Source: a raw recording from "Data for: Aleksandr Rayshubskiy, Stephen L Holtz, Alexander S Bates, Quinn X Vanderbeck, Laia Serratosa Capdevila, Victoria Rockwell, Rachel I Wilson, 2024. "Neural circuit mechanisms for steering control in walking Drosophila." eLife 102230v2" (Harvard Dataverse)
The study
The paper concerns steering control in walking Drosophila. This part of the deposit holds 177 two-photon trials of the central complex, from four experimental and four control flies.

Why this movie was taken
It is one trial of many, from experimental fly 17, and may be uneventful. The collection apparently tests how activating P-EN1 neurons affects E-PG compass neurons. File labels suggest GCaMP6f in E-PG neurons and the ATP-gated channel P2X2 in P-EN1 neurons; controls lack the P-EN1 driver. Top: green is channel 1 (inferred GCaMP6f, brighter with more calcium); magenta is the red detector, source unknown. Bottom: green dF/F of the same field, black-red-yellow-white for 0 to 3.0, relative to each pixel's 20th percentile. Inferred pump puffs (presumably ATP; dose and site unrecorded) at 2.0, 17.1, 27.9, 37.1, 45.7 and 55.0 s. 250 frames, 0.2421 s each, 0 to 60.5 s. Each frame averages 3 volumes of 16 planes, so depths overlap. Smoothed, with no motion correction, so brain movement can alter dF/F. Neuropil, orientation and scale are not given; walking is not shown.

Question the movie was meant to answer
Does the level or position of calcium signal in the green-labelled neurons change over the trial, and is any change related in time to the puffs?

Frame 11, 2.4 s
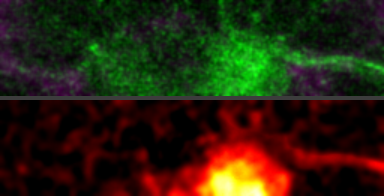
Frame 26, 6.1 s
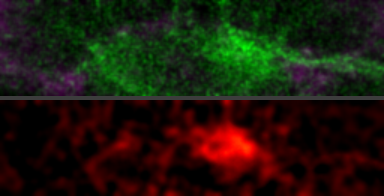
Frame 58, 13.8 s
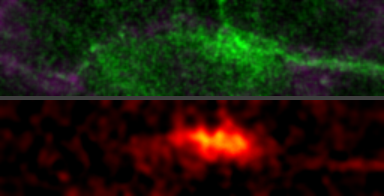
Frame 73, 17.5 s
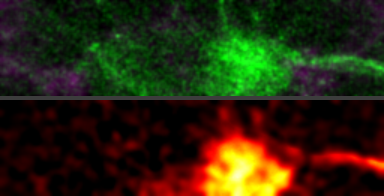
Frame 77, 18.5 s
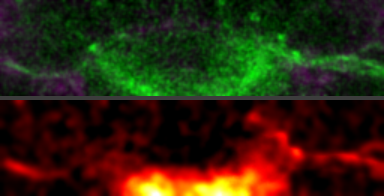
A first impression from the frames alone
All six puffs end in the same E-PG wedges whatever the compass was doing before. Seen: strong low-flank activity follows every puff (2.4, 17.5, 28.4, 37.9, 46.4, 55.9 s), from a strong crest bump, weak activity spread across both sides, or near silence. After the fourth puff it appears directly in the low flank. Known: offset P-EN1 input should shift an existing bump by an amount relative to its position. Inference: a common endpoint looks more like a setpoint than a fixed shift, perhaps because the puff reaches only P-EN1 cells of some columns or one side of the bridge. Most visible starting bumps were near the crest and the field edge crops the endpoint, so the two models are not cleanly separated.

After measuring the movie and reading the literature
Puffs send fly compass to one fixed place
In two flies, all 19 puffs meant to activate P-EN1 turning neurons were followed by compass activity at one place per trial, as the source paper's Methods already say, but only two of those puffs came when the activity lay on the other side, and one of those two starts was faint.

Two limits first. The test that would settle the question, starts spread round a whole ring, cannot be run on these cropped movies; the nearest version rests on two left-side starts, one weak. The cause was not tested at all.

E-PG neurons carry a single bump of activity that tracks heading, and P-EN1 neurons push it round the ring when the fly turns. A puff that only imitated a turn should move the bump by a set amount; one that always drove the same few P-EN1 cells should bring it to a set place.

The observation holds. In fly17, 6 of 6 puffs end in the low right flank, at a dF/F of 2.6-3.0 where windows away from puffs never pass 0.38. In fly23, 13 of 13 puffs end near the bottom centre of the view. Endpoints are tighter than chance along the cropped edge in all four trials and responses are puff-locked in all four, although angular tests were mixed in fly23, with trial19 not significant.

Fly17 alone does not separate the models. Its starts are clustered, green shifts are a regular -37 to -69 degrees, and the dF/F slope, though small, is not zero. In fly23, 11 of 13 puffs started on the right. The two left starts, both in trial 07, moved the opposite way to the same place. That favours a set place, on a thin count.

The control with a visible bump needs care. Fly01 showed a similar low-edge bump after 4 of 9 puff events, but such bumps were frequent at other times and the timing is no better than chance (p about 0.3). The other control is too dim.

Could processing produce this? Sixteen planes are overlaid, so wedges at different depths may look like one, and anything below the crop is seen only as edge glow; 'the same wedges' is therefore really 'the same image place'. Each frame averages three volumes (0.24 s), and dF/F clips at 3.0; green, far less clipped, agrees in fly17 but not in trial19. None of these would time the signal to puffs. Motion is under 1 px in fly17 and about 3 px at most in fly23.

The likely cause, inferred, is that a fixed pipette near one bridge glomerulus recruits the same P-EN1 columns each time. The finding is already in the source paper: its Methods say the bump 'tended to jump to the same location in every trial', and that puffs were hand-timed to enlarge jumps, which may explain the clustered starts. What remains is a small quantification in two flies. Local stimulation of compass cells moving the bump to the stimulated place is attributed to Kim et al. 2017 in PMC9286743.

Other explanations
1) Fixed shift from similar starts. For: clustered starts and regular green shifts in fly17, non-zero dF/F slope, 11 of 13 fly23 starts on the right, and hand-timed puffs that select starts. Against: 2 of 2 left starts moved the opposite way, one of them weak. About 12%.
2) Effect of the puff without P-EN1 P2X2. For: in control fly01 a low-edge bump appeared within 1.1 s after 4 of 9 puff events (max minus pre 0.98, 1.07, 1.03, 1.24), at similar x (226-233) for the three single-window cases. Against: 5 of 9 events gave none, 9 of 13 such peaks came at other times or later than 1.1 s, and circular shifts give p = 0.30 (count) and 0.33 (mean); the rise before the 35.7 s puff had already begun. The paper calls control jumps likely coincidental. One testable control trial cannot exclude it; about 5%.
3) Projection, averaging, crop or motion. See the full report: these can blur or merge endpoints but not time them to puffs. About 3% as the main cause.
4) The fly turning to one heading after each puff. Untested here because walking is not shown; the rise starts within 0.2-0.4 s, whereas the paper puts compensatory turns usually 1.0-1.5 s after the jump. Unlikely.

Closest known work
PMC12279373 (opened in part) is nearest: same experiment and same statement. What is left as new is only a small quantification: endpoint spread in 4 trials, and 2 left-start puffs in one trial moving opposite to the right-start ones. PMC9286743 (opened, passages): a ring-attractor model reproducing Kim et al. 2017, where local optogenetic stimulation of heading cells makes the bump jump to the stimulated place; same outcome, but direct compass-cell stimulation rather than P-EN1. PMC5440168 (opened, passages): P-EN activation raises E-PG calcium ex vivo; no common endpoint in those passages. PMC10881393 (opened, passages): nothing relevant found. Green et al. 2017 and 2019: not opened; searches did not return them and the ids tried were wrong or not in the collection.

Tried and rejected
Matplotlib 'hot' colour inversion (residual 3.4 grey levels) rejected for an equal-thirds black-red-yellow-white map (0.31). Mixed or adverse fly23 results: angular clustering against random times was p = 0.0175 (dF/F) and 0.0635 (green) in trial14, 0.12 and 0.09 in trial19, 0.0065 and 0.0365 in trial07. Green phases in trial19 (-149 to 179 deg) disagree with dF/F (-71 to -119 deg), probably because most of the endpoint is past the crop. Trial19 evoked low-region dF/F was 0.1-0.5, mean 0.225 against a null 95th percentile of 0.22. Endpoint peak above every off-puff window: 6 of 6 main, 3 of 4 trial14, 1 of 5 trial19, 0 of 4 trial07. The edge-strip x test, added because the angular test is weak at the crop, was significant in all three. Control fly01: my first-pass angular test had left out the bursts before 12.6 s and I had not viewed its frames; the full check is checks. Its endpoint x SD was 42.1 (p = 0.96). Fly03 clustering is a static background effect in a recording with no visible bump. Red-channel dye as a puff marker: no consistent rise. Red-channel shift in fly23 reached about 3 px, small against the jumps.

